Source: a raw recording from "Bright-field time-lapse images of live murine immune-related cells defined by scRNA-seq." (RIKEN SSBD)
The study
The depositors filmed single live mouse cells in bright field, isolated them with an automated cell picker and profiled each by single-cell RNA sequencing, which gave its type. One set covers three cell lines (T cell, leukemia, hematopoietic progenitor); the other covers primary blood CD4+ T, CD8+ T and B cells.

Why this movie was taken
It is one of many recordings pairing a cell's appearance with its sequenced type, and was not chosen for any event. It shows one cell assigned to the leukemia line; the three lines were apparently imaged as a mixture (inferred from the file name). Nikon Ti2-E, 20x objective, one focal plane, no fluorescent marker; brightness is optical contrast and depends on focus. 30 frames, 1 min apart, 0 to 29 min. The field is a 32 x 32 µm crop, enlarged 4x to 0.08 µm per pixel with fixed contrast; no frames dropped or averaged. The crop appears re-centred on the cell in each frame (inferred), so travel cannot be judged. No treatment is recorded; medium, temperature and substrate are unknown.

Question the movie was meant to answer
What do the outline, size and internal texture of this live cell look like, and do they change over 29 min?

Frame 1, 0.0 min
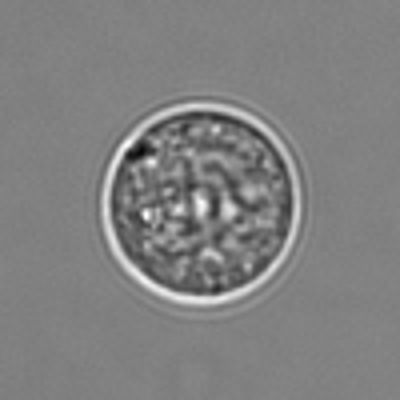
This is a single mouse leukemia-line cell, identified by its RNA profile rather than its appearance. A contractile actin cortex under the plasma membrane, working against the pressure of the cytoplasm, rounds up a blood-derived cell that is not firmly attached. Roundness is not a fixed trait here, though: two isolated cells given the same line assignment in companion recordings are mostly elongated and push out protrusions. Inside, a large nucleus is typically surrounded by a thin cytoplasm packed with mitochondria, vesicles and sometimes lipid droplets, which motors and thermal jostling keep moving. With no marker, contrast comes only from refractive-index differences and focus, and the recording asks how stable this form is over half an hour.

At the start the cell has a nearly perfect circular outline and is probably a sphere, about 15 µm across. That is about twice the 7.4 µm implied by the volume reported for naive human T cells (PMC10225623), in keeping with a growing blast-like cell. It shows no blebs, uropod or lamellipodium, so its cortical tension looks even, and its smooth, sharp, unbroken edge suggests an intact membrane. The interior is coarsely grained, with bright spots and winding dark bands near the middle that could be nuclear folds, chromatin or nucleoli, or organelles lying over the nucleus; no nuclear boundary can be traced. One elongated dark body, roughly 2 by 1 µm, lies against the cortex, probably a dense granule, droplet or vacuole, two of these side by side, or adhering material. Roundness alone could also fit mitosis, but no metaphase plate is evident.

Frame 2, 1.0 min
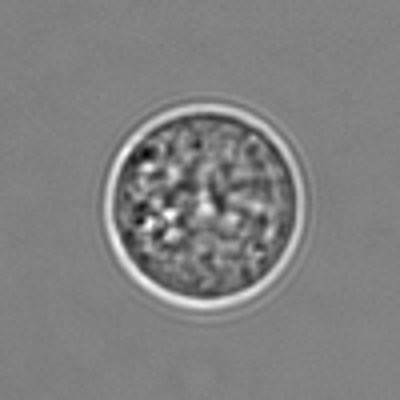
The cell's interior rearranges within a minute while its cortex holds the same sphere, with no bleb, protrusion or clear change in diameter. The winding dark bands have largely broken up into new patches. On the side that carries the dark body, several strongly refractile granules now stand out, probably vesicles, lysosomes or lipid droplets. In other cells, motors carry organelles at roughly 0.1 to 1 µm per second, so one minute is ample time to reshuffle a crowded cytoplasm, and individual grains cannot be matched across this gap.

A slight roll of the loosely held cell, or a small focus shift, could also bring a different layer into view. The dark body remains near the same stretch of cortex and is still elongated, with a dark inner end and a fainter end toward the cortex, so it may be two neighbouring objects. A bright pair persists near the centre, which argues against a large rotation. The rapid loss of the bands makes stable nuclear folds a less likely explanation for them, unless the cell tilted.

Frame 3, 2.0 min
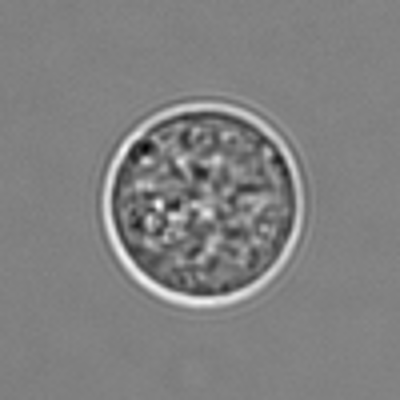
The cell keeps its organelles loosely sorted by region while reshuffling them locally, inside a cortex that still holds a smooth sphere of unchanged size. The refractile granules are still gathered on the same side but in a new arrangement, with fewer very bright members and some ring-like profiles. Motors and thermal jostling could do this if crowding or cytoskeletal tethering kept the granules in one area. An organelle-rich pocket beside an off-centre nucleus is one possible reason, but no nuclear boundary confirms it.

The dark body and the bright spot beside it have stayed together next to the same cortex, so they may be one refractile object or two neighbours, held in the cortical actin or stuck outside. One bright central spot remains while its partner has faded, and a new dark spot lies under the cortex across the cell. Vertical movement through the single focal plane could explain both. The lasting landmarks again argue against a large roll.

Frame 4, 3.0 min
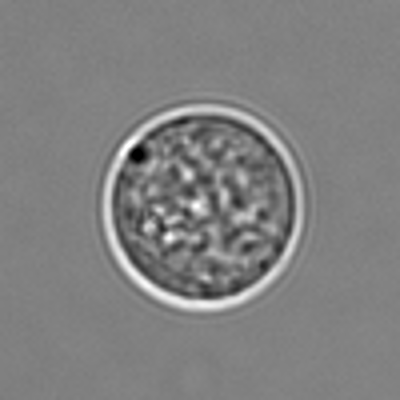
The cell goes on stirring its contents inside an unchanged smooth sphere, and the dark body beside the cortex changes from an elongated, two-ended shape into one discrete round particle. It is now a very dark spot roughly 1.4 µm across, in nearly the same place, while the bright spot beside it has gone. Two overlapping objects may have come into line or one may have left focus, or a single body may have turned or shifted vertically. A dense granule, lipid droplet or attached particle would all still fit. Its staying put while the interior reshuffles suggests tethering or confinement near the cortex.

The refractile granules remain clustered on the same side in another arrangement, and a bright central spot persists, supporting local mixing within a loosely kept layout. The dark spot under the opposite cortex has faded and another appears farther along that edge; one minute is too long to tell whether they are the same organelle.

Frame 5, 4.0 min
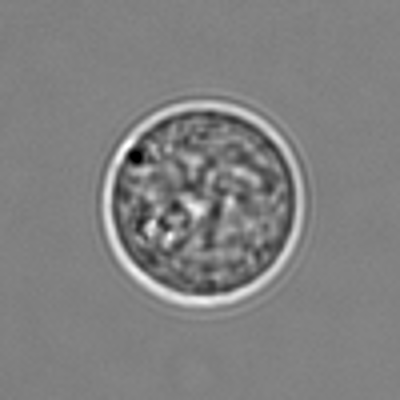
The cell now shows that its contents are not all equally mobile: one group of organelles holds together while the texture around it is replaced. Two bright granules in the refractile cluster and the bright central patch keep nearly the same spacing as a minute ago, and the dark body stays beside the same cortex. This refines my earlier remark that grains cannot be matched across a minute: a few probably can. Crowding or cytoskeletal anchoring could hold them; a pocket around the centrosome is only a guess.

Across the cell, the curved bands have given way to finer grain, and the dark spot under that cortex is no longer distinct, so it was probably a passing organelle or focal pattern. A short dark bar, roughly 3 µm long, now lies beside the central patch. It is too short and irregular to call a metaphase plate, and may be a nuclear fold or aligned organelles. The outline stays smooth and round, with no measurable size change.

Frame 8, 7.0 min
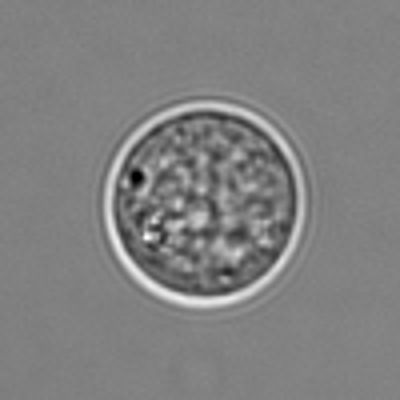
The dark body near the cortex is not fixed in place. It sits a fraction of a micrometre farther inward by 6 min, then shifts about 1.4 µm along the cortex toward the refractile cluster in the next minute. My earlier suggestion of tethering therefore needs softening to loose confinement. Motor transport, diffusion or slow cortical flow would all be fast enough. The cluster also moves the same way, but by only about 0.4 µm, and texture elsewhere in the cell is turned slightly in this direction too. A small roll of about 5° probably contributed, while the body's own swing of about 13° needs extra local movement or a tilt. Bright texture now separates the body from the edge, which favours an internal granule or droplet, but it could still lie on the upper or lower surface.

The refractile granules keep their region and rearrange again. The short dark bar shrinks to a compact spot by 5 min and has mostly faded by 7 min, making a lasting nuclear fold less likely. The cortex still holds the same smooth sphere, without blebs or measurable swelling.

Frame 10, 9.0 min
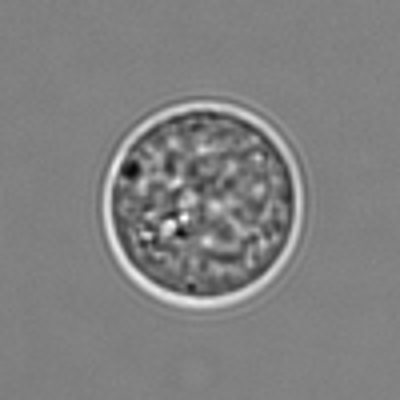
The dark body reverses course, so it appears to wander within a patch of cortical cytoplasm rather than travel steadily along the edge. By 8 min it has shifted about 0.8 µm away from the refractile cluster and outward, undoing much of its last move, and by 9 min it has barely moved again. Texture over much of the cell turns back by roughly 4° in the same minute, so the cell may have rocked one way and then the other, carrying the body partly with it. A roll in the focal plane cannot supply the outward part of the move, about half a micrometre, which needs confined diffusion, a motor pull or a tilt. The body now abuts the cortex, so the bright gap I used to favour an internal position was temporary and does not settle the question.

The refractile cluster now reaches inward as a row of about three bright granules, roughly 3 to 4 µm long. The row persists from 8 to 9 min, so it is more than a momentary glint. The innermost may be the former central patch, and granules rising into focus could explain the new brightness as well as inward transport. The cortex still holds a smooth sphere of unchanged size.

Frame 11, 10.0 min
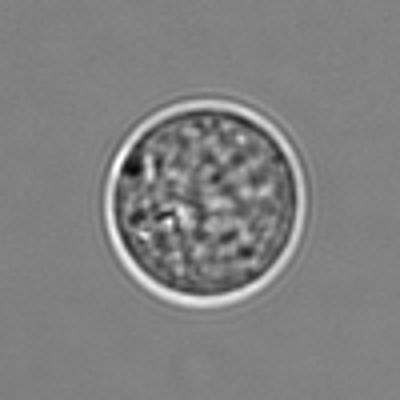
The cell keeps its inward row of refractile granules for another minute, but much of its brightness is lost. Three bright patches remain at nearly the same spacing, shifted together by only about 0.3 µm; the middle one sits under a short dark band that was not there before, and the innermost is faint. The arrangement therefore outlasts its contrast, which fits granules leaving the focal plane or a denser organelle moving across them better than true scattering. The region still keeps its refractile character, as expected of a loosely confined organelle pocket, while texture elsewhere has changed more.

The dark body has hardly moved since 8 min, so its wandering includes pauses, perhaps while it is caught in cortical actin or crowded cytoplasm. Its dark signal now blends into the cell margin, and a bright rod about 2 µm long lies just inward. The rod could be a mitochondrion or two vesicles in line. The small dark spot under another part of the cortex has vanished, while the smooth sphere keeps its size.

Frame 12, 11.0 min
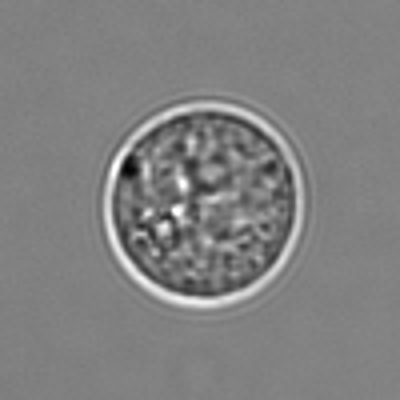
The cell brings more refractile granules into view on the side where they have clustered since the start, so this organelle-rich region outlasts each arrangement within it. Two central members can probably be matched to the granule and fainter patch of a minute ago, each displaced by only about half a micrometre and now brighter. Another bright granule stands roughly 2 µm beyond them toward the upper interior, where nothing comparable was visible. Motor transport could carry it there in a minute, but rising into the focal plane would look the same, and the finer grain across the lower cytoplasm makes a change of optical layer or slight tilt plausible.

The dark body stays pressed against the cortex, and the rod just inward persists, though fainter, so that pairing is more than a momentary glint. A pale patch with a broken dark rim, near the middle, could be a nucleolus, a vacuole or chance overlap. The cortex keeps the same smooth sphere.

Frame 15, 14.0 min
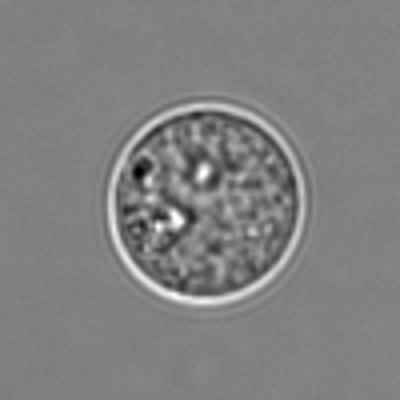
The cell lets its dark body drift off the cortex again while its refractile organelles draw into a tighter group. The body stays pressed to the edge through 12 min, starts inward by 13 min, and by 14 min lies about 0.7 µm deeper, with cytoplasm clearly between it and the margin. This second excursion supports loose confinement over firm anchoring. The bright spot beside it is back, so my 3-min doubt about a lasting pair may have been too strong, though an optical fringe could also come and go.

The cluster dims at 13 min, then returns as a compact bright group with a wedge-shaped dark border. Beyond it the texture is finer, perhaps the nucleus, but no closed envelope shows. A ring-like profile, probably a vesicle, holds its place near the cortex from 13 to 14 min. Near the middle, a bright rod at 13 min gives way to a dark-rimmed bright spot about 2 µm away; transport or a focus change could explain it. The sphere stays smooth.

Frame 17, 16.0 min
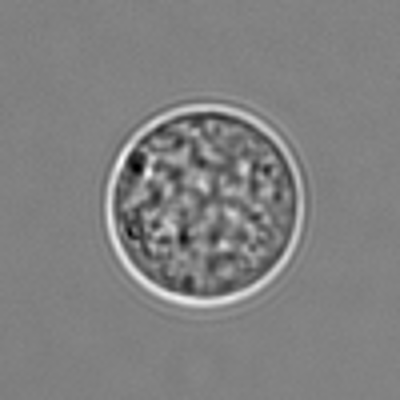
The cell's tight group of refractile organelles fades within two minutes without fully losing its layout. The granules are dimmer by 15 min but nearly in place, and by 16 min that region holds only modest spots and one new dark one, with part of the earlier pattern still traceable about a third of a micrometre away. The bright central spot has already faded at 15 min, leaving weaker patches nearby. Granules leaving the focal plane would explain such a loss of contrast better than wide dispersal, although local mixing could add to it; the unchanged rim argues against a large focus shift, though not a small tilt.

The ring-like profile stays by the same cortex, now for at least three minutes, so this probable vesicle is less mobile than its neighbours. The dark body slides about 0.4 µm toward it, then returns by roughly 0.8 µm and presses outward against the cortex by 16 min. Its bright companion stays beside it throughout, favouring one refractile object or two linked ones.

Coarse patches and winding bands now cross the zone I tentatively called nucleus, weakening that guess unless cytoplasm overlies it. The cell remains a smooth sphere of the same size.

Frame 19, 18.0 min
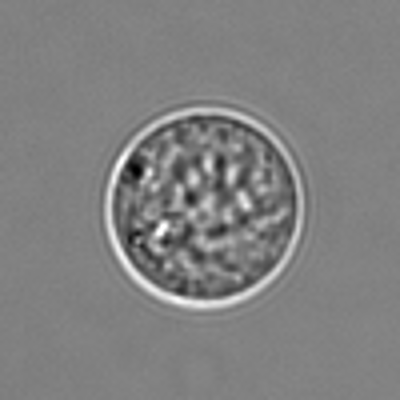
The cell shows strongly refractile material again in the same pocket that had dimmed by 16 min, which supports a lasting organelle-rich region whose contents come and go from view. By 17 min a bright rod about 2 µm long lies there, close to where a pair of granules lay at 15 min and with a similar slope, so the pair may have returned to focus, although a new arrival would look the same. By 18 min the rod has moved only about a third of a micrometre and looks shorter and steeper, consistent with a mitochondrion or paired vesicles turning or tilting.

The ring-like profile breaks into a dark chain, then a ring reappears about 0.6 µm farther along the cortex. If it is the same vesicle, it is less fixed than I suggested. The dark body shifts only a few tenths of a micrometre each minute, while its bright companion fades and returns, as an optical fringe might.

By 18 min several elongated bright spots, about 1 to 1.5 µm long, form a loose arch across the middle, with finer grain beneath. They could be mitochondria over the nucleus or chromatin coming into focus; their sudden appearance alone does not show chromosome condensation. The cortex stays smooth, round and unchanged in size.

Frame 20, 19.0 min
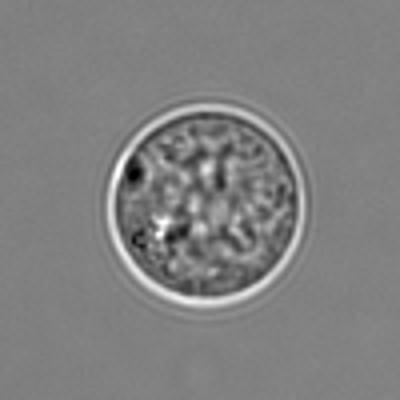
The cell dissolves most of the central arch within a minute but keeps its refractile organelles in place, so the two regions again differ in how long their patterns last. One bright spot of the arch remains, shifted by about half a micrometre, beside a dark bar that has lengthened to roughly 3 µm. Such quick loss fits mitochondria or vesicles passing through the focal plane better than condensed chromosomes, though a small tilt could also do it.

In the organelle-rich pocket, the bright rod becomes a branched pair of spots with a larger dark patch alongside, perhaps because a second granule has joined it or the rod has turned. The ring by the cortex stays put as an open, dark-edged C, consistent with the same slow vesicle.

The dark body slides about half a micrometre along the cortex toward the pocket, while the pocket itself barely turns, so this step is probably the body's own. A diffuse pale rim replaces its bright companion. That favours an optical fringe over the linked second object I suggested at 16 min. The cortex remains smooth and round.

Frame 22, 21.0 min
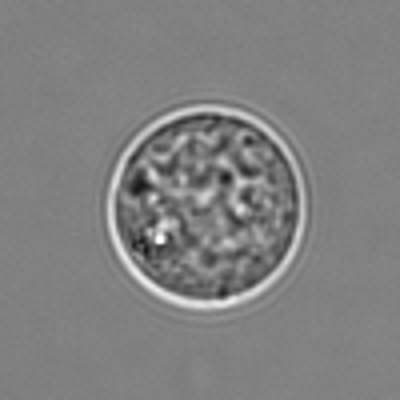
The cell's dark body continues on a third excursion, again toward the refractile pocket, and leaves the margin. It moves about 0.4 µm by 20 min and roughly another 0.5 µm by 21 min, when its centre lies about 1.7 µm from the inner edge, deeper than at any earlier minute. The return visit to this stretch of cytoplasm supports loose confinement. It also turns from a crisp, very dark spot into a paler wedge, so it has probably moved partly out of the focal plane or overlapped another organelle.

In the pocket, the branched pair separates into two bright spots by 20 min. One stays within a few tenths of a micrometre and remains the brightest at 21 min, while the other dims and the dark patch alongside fades. The nearby ring becomes a cluster of dark specks, so a single intact vesicle is now less certain.

The central dark bar is gone by 20 min, and coarser patches fill part of the cytoplasm by 21 min, consistent with mixing or a slight tilt. The cortex still holds the same smooth sphere.

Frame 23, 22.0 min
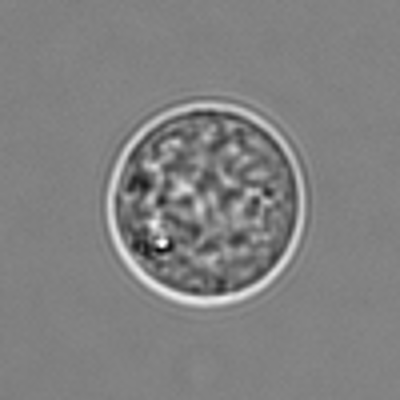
The cell keeps its brightest refractile granule in the organelle-rich pocket while most of the texture around it is replaced. Relative to the cell, this granule moves about half a micrometre toward the nearby cortex and gains a sharp dark crescent on its outer side. A dense, strongly refracting body such as a lipid droplet or lysosome shifting slightly in depth could look like this, as could a dark granule arriving beside it. The fainter patch next to it is now a separate bright spot, and the dark specks by the cortex hold their place, so this pocket again mixes more slowly than the rest.

The dark body pauses after its excursion but spreads into a paler, two-lobed patch. This continues its loss of sharpness and fits defocus or overlap better than true splitting, which one frame cannot establish.

The compact dark spot near the middle is gone, and new patches fill that area. The cortex remains smooth and round, with no measurable size change.

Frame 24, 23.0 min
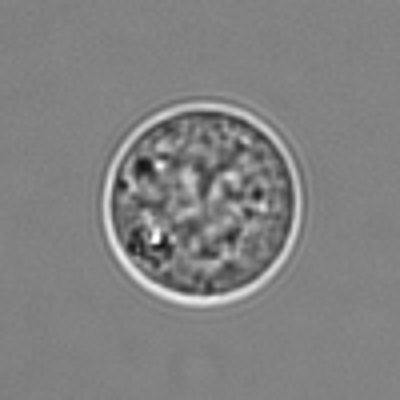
The cell's two-lobed dark patch resolves into two separate dark spots within a minute. A compact, very dark one about 1.5 µm across, probably the original dark body, lies about 1.4 µm farther from the refractile pocket with a bright companion on its inner side. A smaller one abuts the cortex. This corrects my 22-min preference for defocus: overlap of two neighbouring objects now looks more likely, though splitting cannot be excluded and either spot could be the original. If the larger one is, it has turned back again, as loose confinement predicts.

In the pocket, the brightest granule shifts only about half a micrometre but becomes a short rod, while the dark specks extend into a chain around it, perhaps because granules have gathered or risen into focus. Across the cell, a pair of dark spots also shifts only slightly, arguing against a large roll. A Y-shaped dark cleft near the middle could be a nuclear fold or chance overlap. The cortex holds the same smooth sphere.

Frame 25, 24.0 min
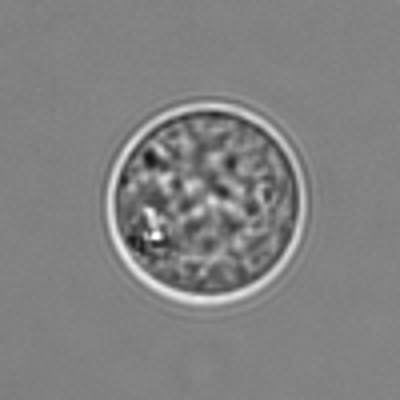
The cell keeps the two dark spots near its cortex separate and widens the gap between them slightly, from about 2.4 to 2.7 µm, which supports two neighbouring objects that had overlapped at 22 min. The larger, probably the original dark body, slides about 0.6 µm away from the refractile pocket, with its centre still well inside the margin, while the smaller moves about 0.3 µm. The pocket shifts about 0.3 µm in the same rotational direction, so a roll of a few degrees could carry all three, with a little independent movement of the larger body on top. The bright companion gives way to a diffuse streak, again more like an optical fringe than a linked granule.

In the pocket, the brightest granule keeps its place within this small shift, and the faint patch beside it becomes a bright rod about 1.5 µm long almost in place. A mitochondrion or paired vesicles rising into focus could do this without sideways transport. The chain of dark specks contracts to a patch near the cortex.

The central Y-shaped cleft is replaced by scattered patches, making a stable nuclear fold less likely. The cortex keeps its smooth sphere.

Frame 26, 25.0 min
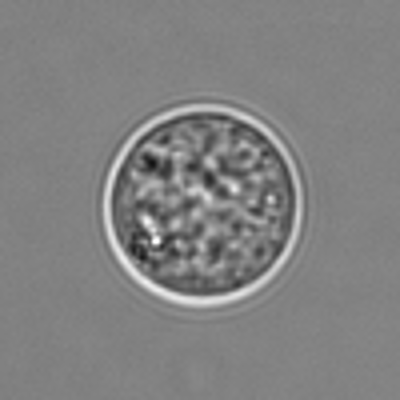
The cell carries its organelle-rich pocket round together by about 5°, or 0.4 µm along the periphery away from the dark body, with the layout inside it nearly kept. The brightest granule and the rod beside it take part in this shift, and the rod tilts until the pair forms an almost continuous row about 2.5 µm long. Rod and granule have now persisted together for a minute, so they may be linked or share a cytoskeletal track, though crowded neighbours moved by the same roll or cytoplasmic drift would also stay together. Texture in other parts of the cell turns slightly the same way, which favours a small roll. The dark specks by the nearby cortex spread into a looser chain.

The dark body moves only about 0.3 µm, so its slide has stopped, but its outline is more irregular. Its smaller neighbour is no longer distinct, having probably left focus or moved, so whether it was a separate, lasting object remains open.

Across the cell, a dark-cored ring gives way to a bright spot about 0.6 µm away, as a vesicle changing depth might look. The central texture is replaced again, while the cortex holds the same smooth sphere.

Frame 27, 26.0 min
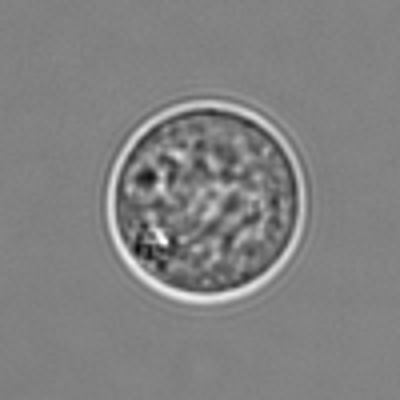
The cell's dark body makes a fourth excursion toward the refractile pocket, sliding about 1.5 µm in a minute, one of its largest steps. It now travels parallel to the cortex with its centre about 2 µm in from the margin rather than against it. The brightest granule in the pocket stays almost still, so the gap between them narrows from roughly 6 to 5 µm. Rotation in the focal plane would have carried both together, so a motor pull or diffusion within loosely confining cytoplasm fits better. The body is now rounder, and a curved dark band stays behind near its former inner side, so the irregular outline at 25 min was probably overlap with a neighbour.

In the pocket, the row of rod and granule does not last: the rod fades to a faint spot almost in place, while the granule lengthens into a bright rod about 1.5 µm long. This weakens the idea that the two were linked. The dark specks form a denser cluster toward the cortex, perhaps granules gathering or entering focus.

Oblique streaks replace the central patches, and could be aligned mitochondria or another optical layer. The cortex holds the same smooth sphere.

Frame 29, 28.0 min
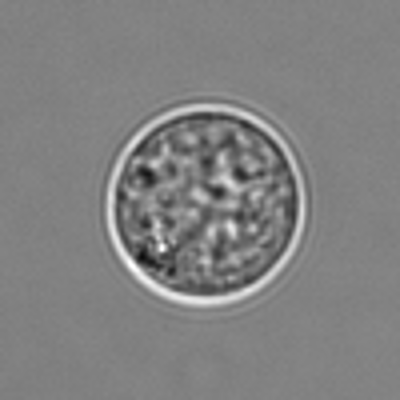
The cell keeps its dark body wandering within the same patch of cytoplasm, now well clear of the cortex. The body moves about 1.2 µm away from the refractile pocket by 27 min, becoming compact and very dark between bright spots, then returns about 0.9 µm toward the pocket by 28 min, paler and more irregular. Only a few tenths of a micrometre of either step is inward or outward, and its centre stays more than 2 µm from the margin. The pocket does not swing with it, so such a quick reversal fits loosely confined diffusion or alternating motor pulls better than a roll in the focal plane, with a depth change or overlap altering its contrast.

In the pocket, the bright rod resolves by 27 min into two granules about 1.4 µm apart. It was therefore probably two neighbours rather than the one lengthened granule I described at 26 min. The inner one dims by 28 min, while the other stays within roughly 0.4 µm over the two minutes. The dark specks draw into a band about 3 µm long near the cortex, perhaps as granules crowd together.

The central streaks give way to curved bright patches, then to coarse dark spots, so they were not a lasting mitochondrial array, unless focus changed. The cortex keeps the same smooth sphere.

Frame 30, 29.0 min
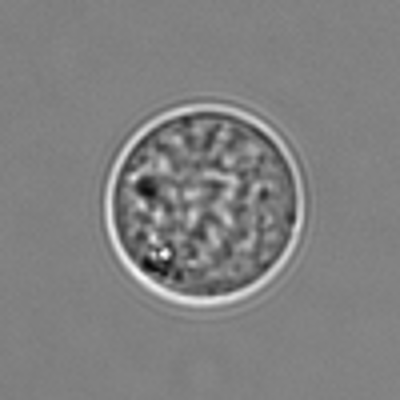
The cell turns as a whole by roughly 9° in the focal plane in this last minute, unlike at 26 min, when the dark body moved alone. The body shifts about 1 µm toward the pocket and becomes more compact, and the pocket's brightest granule and dark band move roughly 0.6 µm the same way, nearly keeping their spacing. Coarse texture on the far side of the cell also lines up again once a turn of about 10° is allowed for. A roll is therefore the simplest reading, although swirling of the whole cytoplasm inside a still cortex would look the same, because the smooth outline carries no landmark. My reading of the body's wandering as purely independent motion does not hold for this step.

A second bright granule appears beside the first, and small dark spots show under other parts of the cortex, perhaps organelles entering focus.

Over 29 min the cell kept a smooth, round outline of about 15 to 16 µm, without visible blebbing, division or measurable swelling. Its contents kept rearranging around a persistent pocket, while the dark body spent the last several minutes deeper inside than at the start. This is consistent with an intact cell, though constant roundness alone cannot establish its cell-cycle state.

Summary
A living cell's rounded form normally reflects its cortex balancing internal pressure, while motors and thermal motion stir its contents. This leukemia-line cell kept a smooth, nearly circular outline of about 15 to 16 µm from 0 to 29 min, without blebbing, polarizing or dividing. Its fine texture, by contrast, was largely replaced from minute to minute outside one region.

Two features lasted longer. A dark body, probably one object but not certainly, was elongated until 2 min and round from 3 min. It wandered back and forth near the cortex, inward around 7 and 14 min and pressed outward around 9 and 16 min. From 20 min it left the margin and did not come back: its centre lay about 1 µm from the inner edge until 19 min and more than 2 µm from it at the end. It overlapped or separated from a neighbour at 22 to 24 min. Refractile granules repeatedly occupied one region, faded at 16 min and were prominent again from 17 min, with dark specks alongside. The whole cell, or all its cytoplasm, also turned slightly at times: about 5° and back between 6 and 8 min, and about 9° between 28 and 29 min. Local transport, these small turns and movement through the focal plane probably all contributed.

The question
The movie answers this partly. The outline is round, smooth and unbroken, and the diameter is about 15 to 16 µm with no measurable change; 0, 7, 16, 23 and 29 min show this clearly. The internal texture is coarsely granular and changes continually, with a dark body near the cortex and a recurrent refractile pocket that keeps its pattern better than the rest. Compare 15, 16 and 17 min for the pocket's fading and return. The movie cannot name the organelles, trace the nucleus or settle the cell-cycle state. One focal plane and one-minute gaps cannot separate transport from depth changes. This rounded form is not typical of the line in general: two isolated cells with the same assignment in companion recordings were mostly elongated and protrusive.

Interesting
1. The refractile pocket shifted about 15 to 20° around the cell between 0 and 29 min, back and forth, with a third to a half of the net shift in the last minute. The dark body ended about 25° the same way but reversed repeatedly. At 28 to 29 min body, pocket and far-side texture turned together, whereas at 26 and 27 min the body moved while the pocket stayed. Small rolls plus independent movement would explain this. The last turn is fairly certain; whether the cell rolled or its cytoplasm swirled is not. Labelling the membrane and nucleus and imaging in 3D would test it.

2. The dark body's repeated returns suggest loose confinement, perhaps by actin or crowding, and its late move inward suggests that a hold near the cortex was lost, or that the cell tilted. Vesicles carrying opposing motors run, pause and reverse in reconstituted systems (PMC10662051), so motor pulls are one candidate. Confidence is moderate, because its identity across minutes and its depth are uncertain. Lipid and lysosome dyes, second-scale 3D tracking, and separate actin and microtubule inhibition would help.

3. Why did this cell stay round when others of its line were protrusive? It could be unattached, preparing for or in mitosis, when cortical tension rises (PMC7423972), or unable to polarize. The movie does not distinguish these. A DNA dye, an adhesive substrate and longer filming would.

